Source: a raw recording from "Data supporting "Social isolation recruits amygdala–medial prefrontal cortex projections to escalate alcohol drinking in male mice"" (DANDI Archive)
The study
The authors image neurons of the basolateral amygdala or medial prefrontal cortex in male mice, before or during social isolation, in a cued two-bottle drinking task and a resident-intruder task. In prefrontal recordings, amygdala axon terminals are light-stimulated on some trials or days; the caption mentions no stimulation here.

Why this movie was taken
It is one trial (13 of 30) of many, collected to relate neural activity to drinking and social contact; it was not chosen for its content and may be uneventful. Freely moving mouse Cohort13b-M2-2, before isolation; prelimbic cortex, one-photon miniscope through a GRIN lens. GCaMP7f brightens when a neuron is active. Left: background-filtered fluorescence. Right: each pixel minus its 25th percentile in the clip (a difference, not dF/F; dips appear black). The clip runs 0 to 59.7 s, 200 frames about 0.3 s apart, each averaging 3 raw frames. Cue light at 9.8 s signals about a minute of access to only the alcohol bottle (15%). No alcohol licks recorded; water licks at 13.1, 19.2-19.6, 22.9-23.0, 26.7 and 30.7 s (unexplained, since only alcohol was offered). Fixed contrast; no motion or bleaching correction by the preparers; scale not recorded; view may be rotated or mirrored.

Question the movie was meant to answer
Does prefrontal activity change around the cue, bottle access or recorded licks, and if so, where and when?

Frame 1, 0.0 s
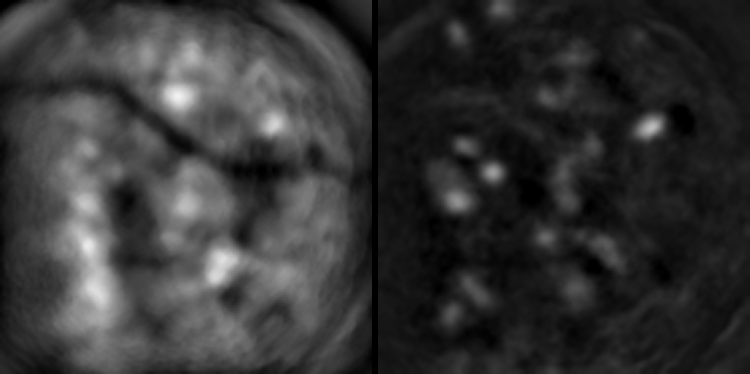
The prelimbic cortex here is a local network of excitatory and inhibitory neurons that helps steer cue-guided and reward-seeking behaviour, partly through input from the basolateral amygdala. When a neuron fires, calcium enters through voltage-gated channels and GCaMP7f brightens, then fades over a good fraction of a second or longer, so each 0.3 s frame reports recent spiking summed, not single spikes. The clip asks whether these cells change around the cue at 9.8 s, the bottle access it signals, or the water licks that follow.

Before the cue, the network is already active, with scattered neurons above their own low level rather than the whole field rising together. A compact soma near the upper vessel stands out most, with several more on the opposite side of the field and fainter, blurred patches in the middle, probably out-of-focus cells or neuropil. Blood vessels, dark because haemoglobin absorbs light and they hold no indicator, cross the tissue. The bright column of cells beside one dark region is only partly raised in the difference view, so much of its brightness is steady: high expression, resting calcium or out-of-focus light. The dark spot flanking the brightest soma could reflect slight brain movement or a quieter neighbour, so I would hold that cell's activity as provisional.

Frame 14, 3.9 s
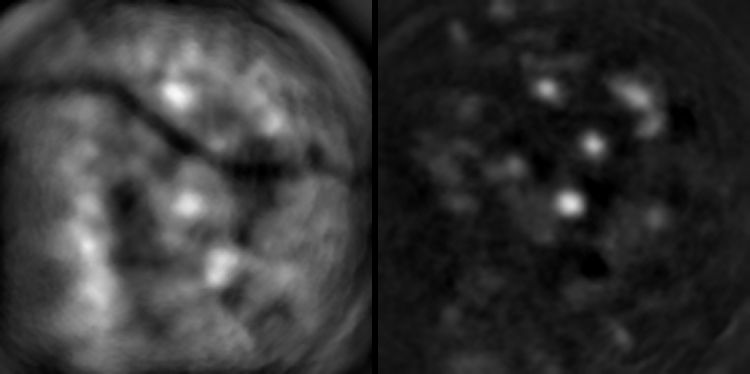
The active set of prelimbic neurons turns over before any cue. One soma in the middle of the field, below the vessel, climbs from about 0.6 s to a peak near 2.7 s. A cell across the vessel rises at about the same time, and a third, between them, follows from about 1.8 s. GCaMP7f responds to a single spike faster than this, so climbs lasting 1-2 s probably reflect repeated firing, with calcium building up. Their staggered onsets and fixed positions argue against a focus shift. Shared input or local excitation could link them, but so could chance.

Meanwhile the cells active at the start, near the bright column, fade, as expected if firing slows and calcium is cleared. The provisional soma also dims, while its neighbour rises by 3.9 s; its dark flank persists despite this, making a movement artefact less likely. The bright soma below the central cell drops below its usual level, through reduced firing or background-filter undershoot. This turnover is the baseline for judging cue responses.

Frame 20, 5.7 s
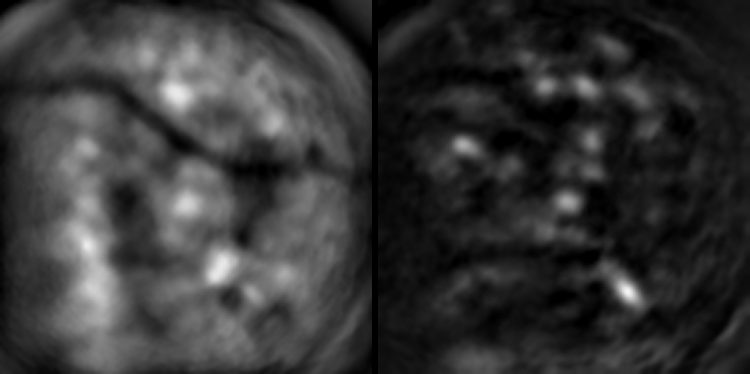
The prelimbic network hands over activity again, still about 4 s before the cue. The strongest newcomer lies beside the bright soma below the central cell: it begins rising near 4.5 s and is still climbing at 5.7 s, consistent with sustained or repeated firing. Its signal is elongated toward that soma, perhaps a cell body with a proximal dendrite, or two overlapping cells. A neuron near the soma that is brightest in the fluorescence view also climbs from about 4.5 s, and one at the top of the bright column follows from 5.4 s. Meanwhile the central cell and those across the vessel dim slowly, probably firing less as calcium clears.

The dipped soma returns toward its usual level, so its suppression was temporary. A compact spot at the vessel's edge jumps at 4.5-4.8 s and then decays slowly, so it is probably a neuron that fired briefly: it appears before the dark bands along the vessel and across the tissue, which suggest slight brain movement only by 5.7 s. The two strongest newcomers, also distinct in the fluorescence view, look neuronal.

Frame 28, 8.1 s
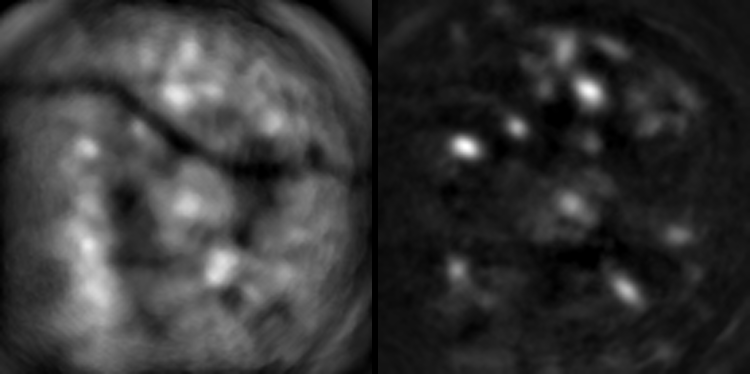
The prelimbic network recruits more neurons while still 1.7 s short of the cue, so this too is baseline activity. The cell at the top of the bright column climbs steeply to 6.6 s and stays high, while the neuron near the brightest soma climbs more gradually to 8.1 s; both probably keep firing, since calcium would otherwise decay. The elongated newcomer fades slowly after about 6.3 s, as expected if its firing slackens.

Further cells join: one beside the vessel emerges near 6.9-7.2 s and is compact by 7.8 s, when cells low in the column and at the upper edge also appear. Another, across the field, follows by 8.1 s. Their near coincidence could reflect shared input, but one instance cannot show that.

The dark bands deepen around 6.6-7.2 s, then largely clear by 7.8 s, fitting transient brain movement; the cells that remain bright afterward are convincing activity. A dark patch on the brightest soma deepens and shrinks with the bands, so movement probably contributes there. It is not the flank I judged at 3.9 s, which lies farther across the vessel: that flank brightens by 7.8-8.1 s, so it probably held a quiet neighbour that has now begun to fire.

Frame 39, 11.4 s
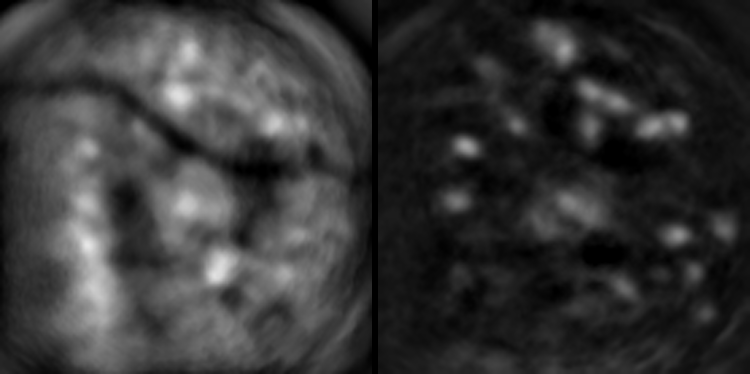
The prelimbic network spans the cue with another change of membership, not a field-wide burst: no more cells rise together here than in other stretches. Two responses that look cue-related start too early: a cell on the far flank climbs from about 8 s to a peak near 9.3 s, and one across the vessel is already up by 8.7 s. Its immediate outer neighbour is rising by 9.6 s and clear by 10.2 s, so it too probably precedes the 9.8 s cue.

Better candidates follow. The sharpest is a mid-column cell, one of those active at 0 s: it is absent at 9.9 s, faint at 10.2 s and bright by 10.5 s, about 0.4-0.7 s after the cue, as expected of a short burst of firing. Two neurons near the brightest soma begin at about 10.5-10.8 s and climb more slowly to 11.4 s, and the central cluster starts to brighten at 11.1 s. These could be cue-driven or part of the ongoing turnover. The older neuron near the brightest soma fades from 8.7 s, and the column-top cell mainly after 9.6 s, probably as firing slackens.

A bright vessel edge and dark band at 9.3-9.6 s indicate brain movement before the cue, largely settling by 11.4 s. Small cells near the far rim strengthen gradually from about 9.6 s, across this movement, so they are less certain cue candidates than the compact mid-column cell.

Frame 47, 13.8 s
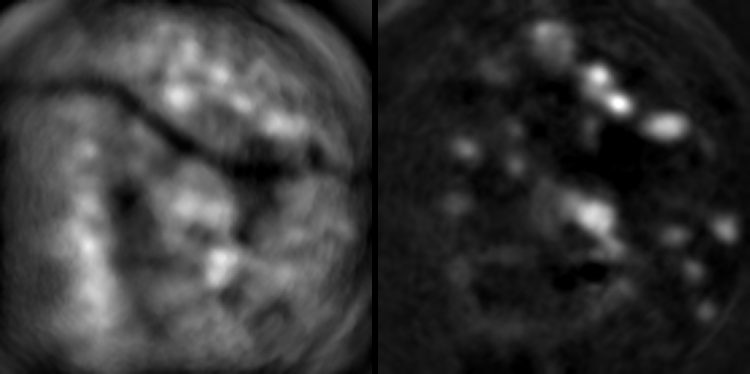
The prelimbic network concentrates its activity in two small groups after the cue, and both ramp up before the first water lick at 13.1 s. Near the brightest soma, one late riser climbs steadily from about 10.8 s and is intense by 12.9 s, while a neighbour begins at about 11.7 s and climbs until 13.8 s. That neighbour is a third cell, just beyond the pair I noted at 11.4 s; the other member of that pair fades. The two adjoining cells across the vessel hold their level until about 13 s, then dim slightly. In the middle of the field, a rounded soma emerges from diffuse signal, rising from about 11.1 s and still brightening at 13.5 s.

These ramps of 2-3 s suggest repeated firing. They start about 1-2 s after the cue, so a delayed cue effect, approach, preparation to lick or ongoing turnover all remain possible; the lick itself cannot have started them.

The column cells fade, including the mid-column cell that jumped just after the cue, so this is not general excitation. The rim cells persist, making them more credible as neurons. The streak beside the central soma at 13.5-13.8 s could be a dendrite, but dark patches deepening nearby suggest movement.

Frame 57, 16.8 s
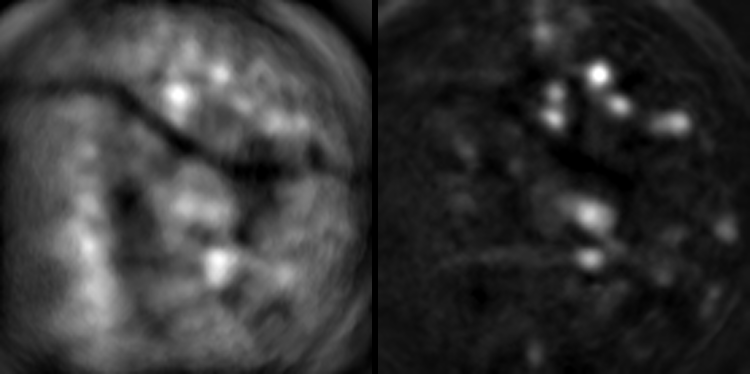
The prelimbic network stays active through a lick-free stretch, but the active cells change one by one. The central soma climbs to a peak around 14.4-14.7 s, then declines slowly, probably as firing slackens. Across the vessel, the outer cell of the adjoining pair brightens sharply from 14.1 s to a peak near 14.7-15.0 s while the inner one fades. This rise begins about 1 s after the 13.1 s lick, so it is the best candidate here for a delayed lick or post-lick effect. Of the two strong cells near the brightest soma, the one closer to that pair fades after 14.4 s. The other dips until about 15.3-15.9 s, then rises to become the strongest at 16.8 s, which suggests a second bout of firing.

The bright soma below the central cell becomes active by 15.3 s and holds steady. A spot at the edge of the brightest soma emerges by 15.9 s, and another over the soma itself by 16.5 s. Dark bands along the vessel show some movement, so the edge spot is less certain.

With the only preceding lick at 13.1 s, the later rises are unlikely to be simple lick responses. Post-lick behaviour or ongoing turnover remain possible.

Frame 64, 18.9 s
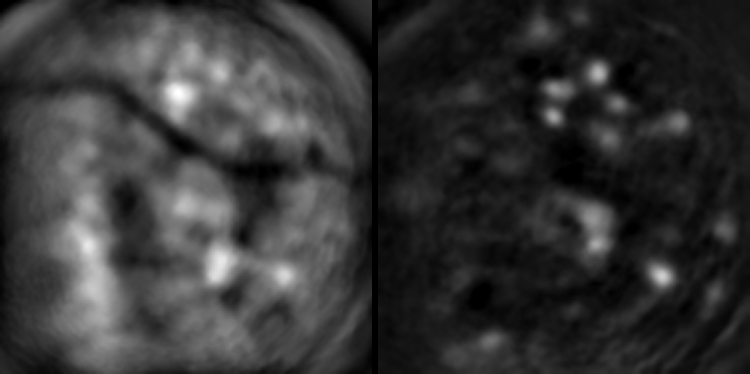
The prelimbic network recruits a new neuron before the next water licks, while its strongest members quieten. This cell, on the far flank beyond the bright soma, is faint at 17.4 s, clear by 18.0 s and still bright at 18.9 s, also standing out in the fluorescence view. Its climb suggests repeated firing. It starts over a second before the 19.2 s lick, so the lick cannot have caused it; approach or lick preparation is possible, as is ongoing turnover.

The strongest cell near the brightest soma peaks around 17.1 s and fades slowly, as does the central soma, fitting reduced firing and calcium clearance. A blurred cell across the vessel emerges from about 18.0 s, and another low in the field from about 17.1 s.

At the bright soma, one spot fades by 18.3 s as another strengthens toward the central cell, probably an overlapping neuron or dendrite. The first spot fades along with a faint movement streak, so my 16.8 s reading of steady firing there is less secure.

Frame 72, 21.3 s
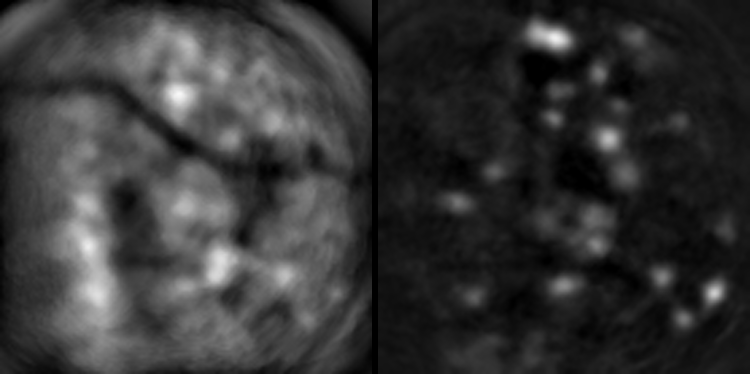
The prelimbic network recruits an unusually broad set of neurons during and after the 19.2-19.6 s licks, about twice as many new rises as in a typical 3 s stretch. The mid-column cell is silent at 18.9 s, visible at 19.2 s and bright by 19.5 s, then fades slowly, as after a brief bout of firing. It starts within about 0.3 s of the first lick. A far-rim cell, faint beforehand, climbs from 19.5 s to 21.3 s. Two adjoining cells at the upper edge climb from a weak patch to become the strongest by 21.3 s, suggesting repeated firing. Others join from 20.4-20.7 s, low in the field, low in the column and beside it.

This timing allows a lick or post-lick effect. The mid-column cell is the same one that jumped just after the cue, so it could respond to both events, but it was also active at 0 s and only faded around the 13.1 s lick. Ongoing turnover therefore remains possible.

The blurred cell across the vessel, already rising before the licks, strengthens, while the far-flank cell, central soma and those near the brightest soma dim, so this is not general excitation. A spot over the vessel is less certain, given the dark patch beside it.

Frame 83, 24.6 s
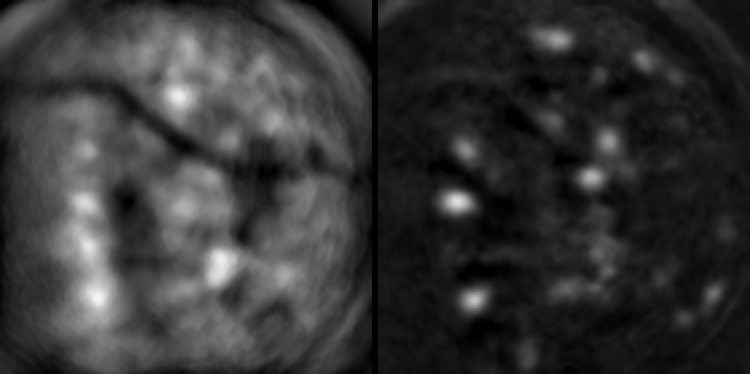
The prelimbic network now recruits the bright column's neurons in sequence around the 22.9-23.0 s licks. A cell low in the column, slightly active since 20.7 s, jumps between 21.9 and 22.5 s, peaks near 22.8 s and then fades slowly, so its rise precedes the licks. The mid-column cell instead dims until 22.8 s, begins to rise at 23.1 s, is bright by 23.4 s and peaks near 23.7-24.0 s. Such abrupt rises suggest brief bursts of firing, with the slow fades reflecting calcium clearance and perhaps weaker continued firing.

The mid-column cell also jumped at the start of the 19.2-19.6 s licks and just after the cue, which strengthens a link to these events, but it was active at 0 s and faded around the single 13.1 s lick, so coincidence remains possible.

A compact cell at the vessel's edge, where a spot flashed near 4.8 s, emerges by 23.4 s and climbs to 24.6 s. The column-top cell, quiet until 23.7 s, is clear by 24.3-24.6 s. Dark bands near the vessel at 24.6 s suggest movement, so this last cell is less certain. An upper-edge neuron rises from about 21.3 s, before the licks, while the adjoining upper-edge pair and the far-rim cell fade: turnover, not general excitation.

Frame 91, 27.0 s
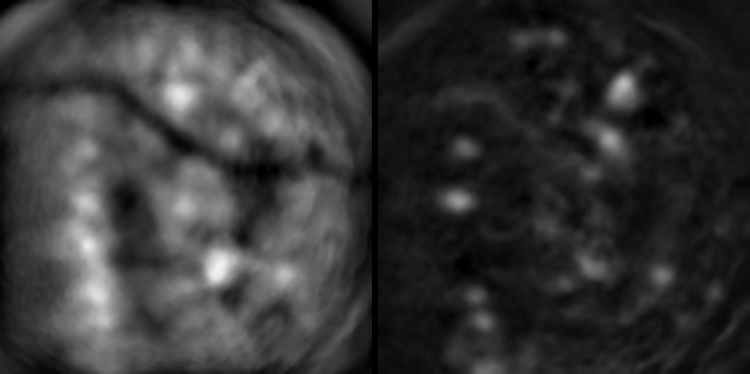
The prelimbic network shifts its strongest activity across the vessel, mostly before the 26.7 s lick. Beyond the brightest soma, an elongated signal appears by 25.5 s, broadens at 26.1 s and is intense and rounder by 26.7-27.0 s. This suggests repeated firing, perhaps in two overlapping neurons given the changing shape. Its start precedes the lick by over a second, so approach or ongoing turnover could explain it, although lick-related input may add to the later climb. Closer to the vessel, an already active neuron dips slightly, then strengthens by 26.7 s.

The mid-column and vessel-edge cells fade, probably as firing slackens. The mid-column cell levels off by 26.1 s and shows no new rise at the single 26.7 s lick, as at the single 13.1 s lick, so it does not respond to every lick. Lower in the column, one cell falls as its neighbour emerges by 26.1 s. The far-flank cell seen around 18 s becomes clear again at 27.0 s, just after the lick.

The column-top cell remains after the dark vessel bands ease, making it more credible than I judged at 24.6 s.

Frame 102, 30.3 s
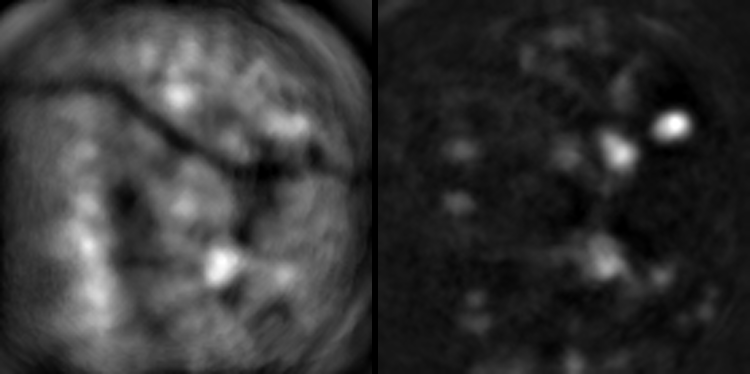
The prelimbic network's strongest activity passes to a neuron across the vessel, the outer cell of the adjoining pair active around the cue and again near 15 s. It is rising by 27.3 s, soon after the 26.7 s lick, reaches a plateau near 28.5 s, holds to 30.0 s and steps up again at 30.3 s, when it is also distinct in the fluorescence view. A plateau of more than a second suggests sustained firing that outlasts a single lick. Post-lick behaviour could drive it, but so could ongoing turnover.

Nearer the vessel, the already active neuron holds or dims slightly until 29.1 s. An adjoining cell then jumps at 29.7 s, shifting the signal away from the brightest soma. A blurred patch beside it also emerges. At the bright soma below the central cell, signal jumps at 30.3 s, in the same frame as the outer cell's second step. These later rises precede the 30.7 s lick, allowing approach, preparation or shared input but not a response to it.

Meanwhile the elongated signal beyond the brightest soma and the column cells fade, and the far-flank cell peaks near 27.6 s before dimming: redistribution, not general excitation.

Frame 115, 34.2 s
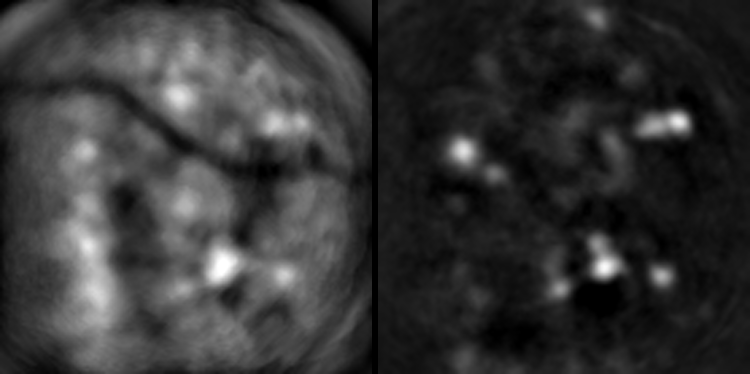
The prelimbic network produces one of its sharpest rises so far around the 30.7 s lick. The bright soma below the central cell, already up at 30.3 s, is most of the way up by 30.6 s together with an adjoining cell or proximal dendrite, stays at its peak from about 31 to 32 s, then fades slowly. This suggests a strong burst, then continued weaker firing as calcium clears. Much of the rise comes before the lick, so preparation or turnover probably started it, and lick-related input may have added to it. The surrounding dark areas deepen at the same time, probably partly from background-filter undershoot rather than inhibited neighbours.

Across the vessel, the neuron nearer the vessel fades while the outer cell stays active and its elongated neighbour joins by 31.5-32.4 s. Later, a cell beside the column emerges by 32.1 s and declines after 33.0 s as the column-top cell climbs through 34.2 s; the far-flank cell also returns by 32.7-33.0 s. The column-top rise lags the lick by about 2 s, so it is no simple lick response, and the mid-column cell that rose with the two earlier lick bouts shows no new rise at this single lick.

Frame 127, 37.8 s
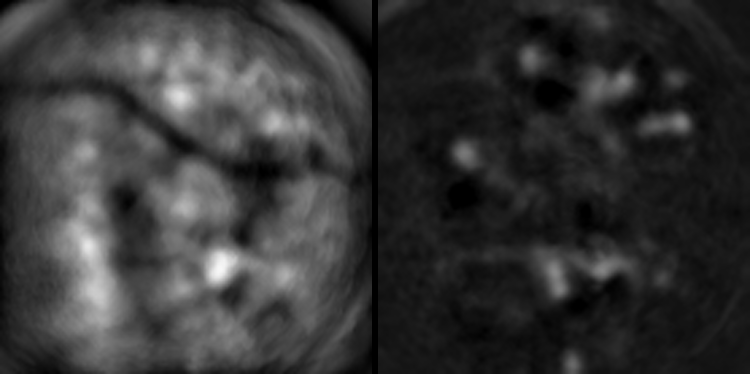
The prelimbic network quietens in its strongest members about 3.5 to 7 s after the last recorded lick, while a few neurons take over. The bright soma below the central cell and its adjoining cell dim steadily. The column-top cell holds until about 34.8 s, then fades, as do the two cells across the vessel, more slowly. The far-flank cell drops mainly after 35.4 s. These gradual declines fit slackening firing and calcium clearance, not abrupt silencing.

Meanwhile, a compact neuron beyond the brightest soma, away from the vessel, emerges by 35.4 s and persists. A cell at the lower edge is clear by 36.0 s, and one between the bright soma and the column strengthens by 36.6-37.2 s. With no lick here, these recruitments more likely reflect other behaviour or ongoing turnover.

At 37.8 s, a streak through the bright soma and dark spots beside several cells suggest brain movement, so the patches that brighten abruptly across the vessel then are provisional.

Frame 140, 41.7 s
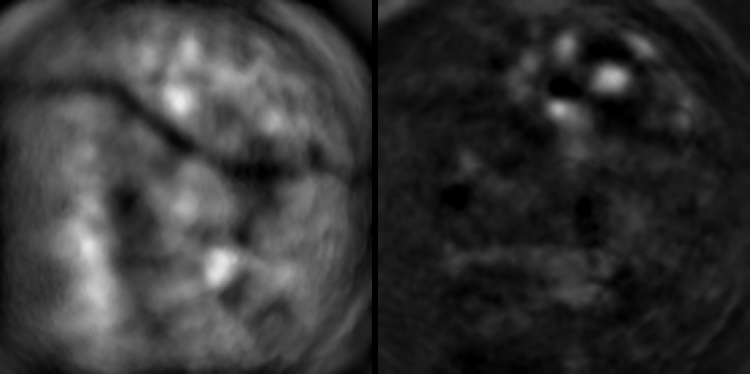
The prelimbic network falls to a lull, then a small cluster takes over across the vessel, with no recorded lick for about 10 s. The column-top cell, the bright soma with its neighbours and the lower-edge cell all dim by 39.6-40.5 s, as slackening firing and calcium clearance would predict. The patches across the vessel that I held as provisional outlast the 37.8 s frame and fade by 39.0-39.6 s, so they were probably partly neuronal. Streaks along the vessel at 38.4 s still indicate movement.

Beyond the brightest soma, one neuron then rises by 40.5 s and is intense at 41.1-41.7 s, suggesting repeated firing. Its dark surround appears with it, fitting background-filter undershoot better than inhibition. Two upper-edge cells follow by 41.1 s and strengthen. A signal at the brightest soma's vessel-facing edge also appears by 41.1 s; its dark partner allows a slight shift, although the vessel bands are weak. Their near coincidence could reflect shared input, but ongoing turnover remains sufficient.

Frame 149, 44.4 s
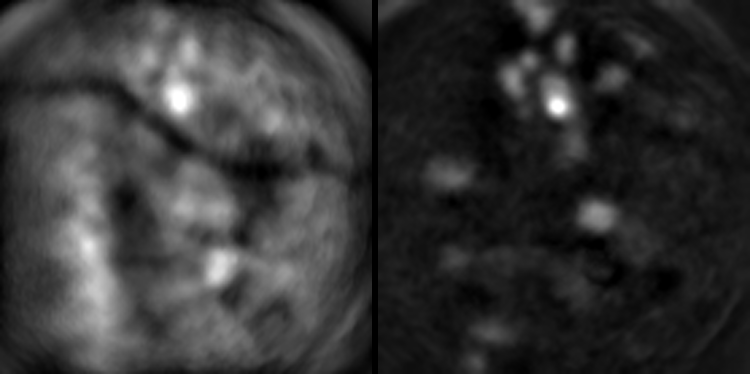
The prelimbic network concentrates strong activity at the brightest soma and then recruits cells across the vessel, more than 11 s after the last recorded lick. The soma's vessel-facing edge climbs from 41.7 s to about 43.2-43.5 s and stays intense, suggesting sustained firing. Its dark partner clears and then brightens by 43.2-44.4 s. This co-activation makes the edge signal convincingly neuronal, rather than the slight shift I allowed at 41.7 s. A curved tail toward the vessel strengthens until about 43.2-43.5 s, then dims; it may be a dendrite or an overlapping cell.

On the soma's other flank, two adjoining cells strengthen one after the other by 42.6 and 43.2 s, while the intense neuron beyond it fades after 42.0 s, probably as firing slackens. An upper-edge signal grows from 43.2 s.

Beyond the vessel, the central soma that ramped before the first lick fires again, rising from about 43.2 s through 44.4 s, this time with no lick near it. Low-field cells emerge from 43.2 s, and an upper-column cell, between the column-top and mid-column cells, is clear only at 44.4 s. Without licks, other behaviour, shared input or ongoing turnover could explain this; the same soma ramping at both times makes its earlier ramp less specific to the cue or lick.

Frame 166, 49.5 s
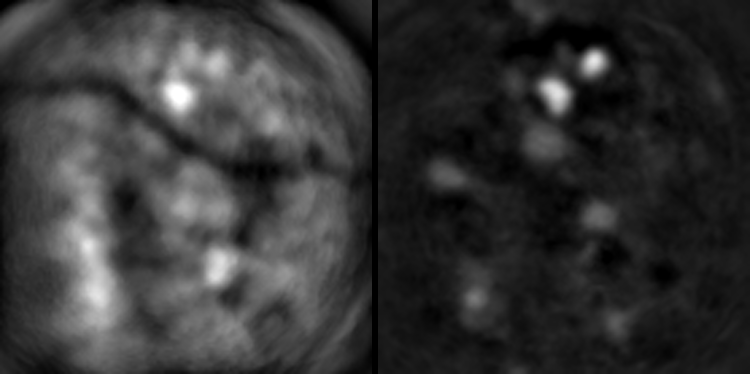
The prelimbic network passes its activity from one set of neurons to another, 14-19 s after the last recorded lick. The upper-column cell jumps between 44.4 and 45.3 s, stays strong to about 46.2 s, then fades slowly, fitting a burst of firing followed by calcium clearance. It is distinct from the column-top cell, which stays quiet. The central soma dims gradually, as do the adjoining cells flanking the brightest soma.

At the brightest soma, the intense vessel-facing edge fades slowly from about 45 s, while the part farther from the vessel strengthens and broadens by 48.6 s. Such opposite changes suggest two overlapping neurons rather than the single co-active soma I implied at 44.4 s. Beyond them, away from the vessel, a compact neuron emerges by 47.1-47.7 s and climbs through 49.5 s, suggesting repeated firing; the dark surround deepening with it is probably filter undershoot.

A low-column cell, the one that jumped before the 22.9 s licks, fires again and peaks near 47.1-47.7 s. The blurred patch over the vessel, clearest at 49.5 s, may be an out-of-focus cell or a vascular change. Without licks, other behaviour or ongoing turnover could explain this.

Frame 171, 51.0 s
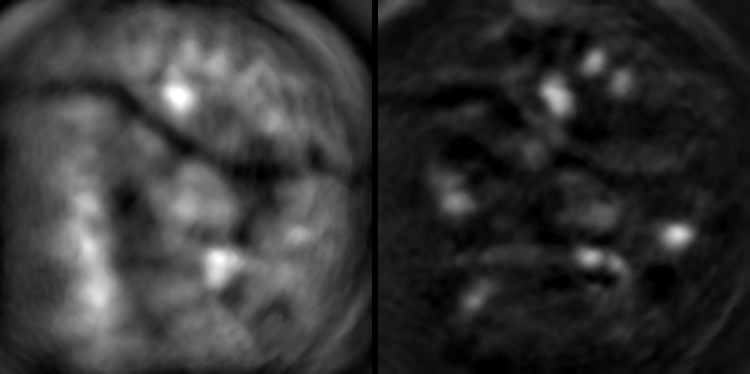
The prelimbic network recruits another staggered set of neurons about 20 s after the last recorded lick. The far-flank cell nearer the vessel, the one that peaked just before the cue, is faint at 49.8-50.1 s and climbs to become one of the strongest by 51.0 s, also distinct in the fluorescence view, suggesting repeated firing. Beside the bright soma, the adjoining cell or dendrite emerges by 49.8 s and strengthens to 50.4 s. Near the brightest soma, the compact neuron that was climbing at 49.5 s now fades as a neighbour joins by 50.1-50.4 s. In the column, activity spreads by 50.4 s from the fading upper-column cell to the mid-column cell just below it. This is the cell that rose after the cue and with two lick bouts, so it can also fire with none of these events.

Dark bands along the vessel and a streak through the bright soma appear abruptly at 50.7 s, indicating brain movement. The new spot on that soma and the breakup of the blurred vessel patch are therefore doubtful, whereas the earlier rises are convincing activity. Without licks, other behaviour or ongoing turnover is the likelier explanation.

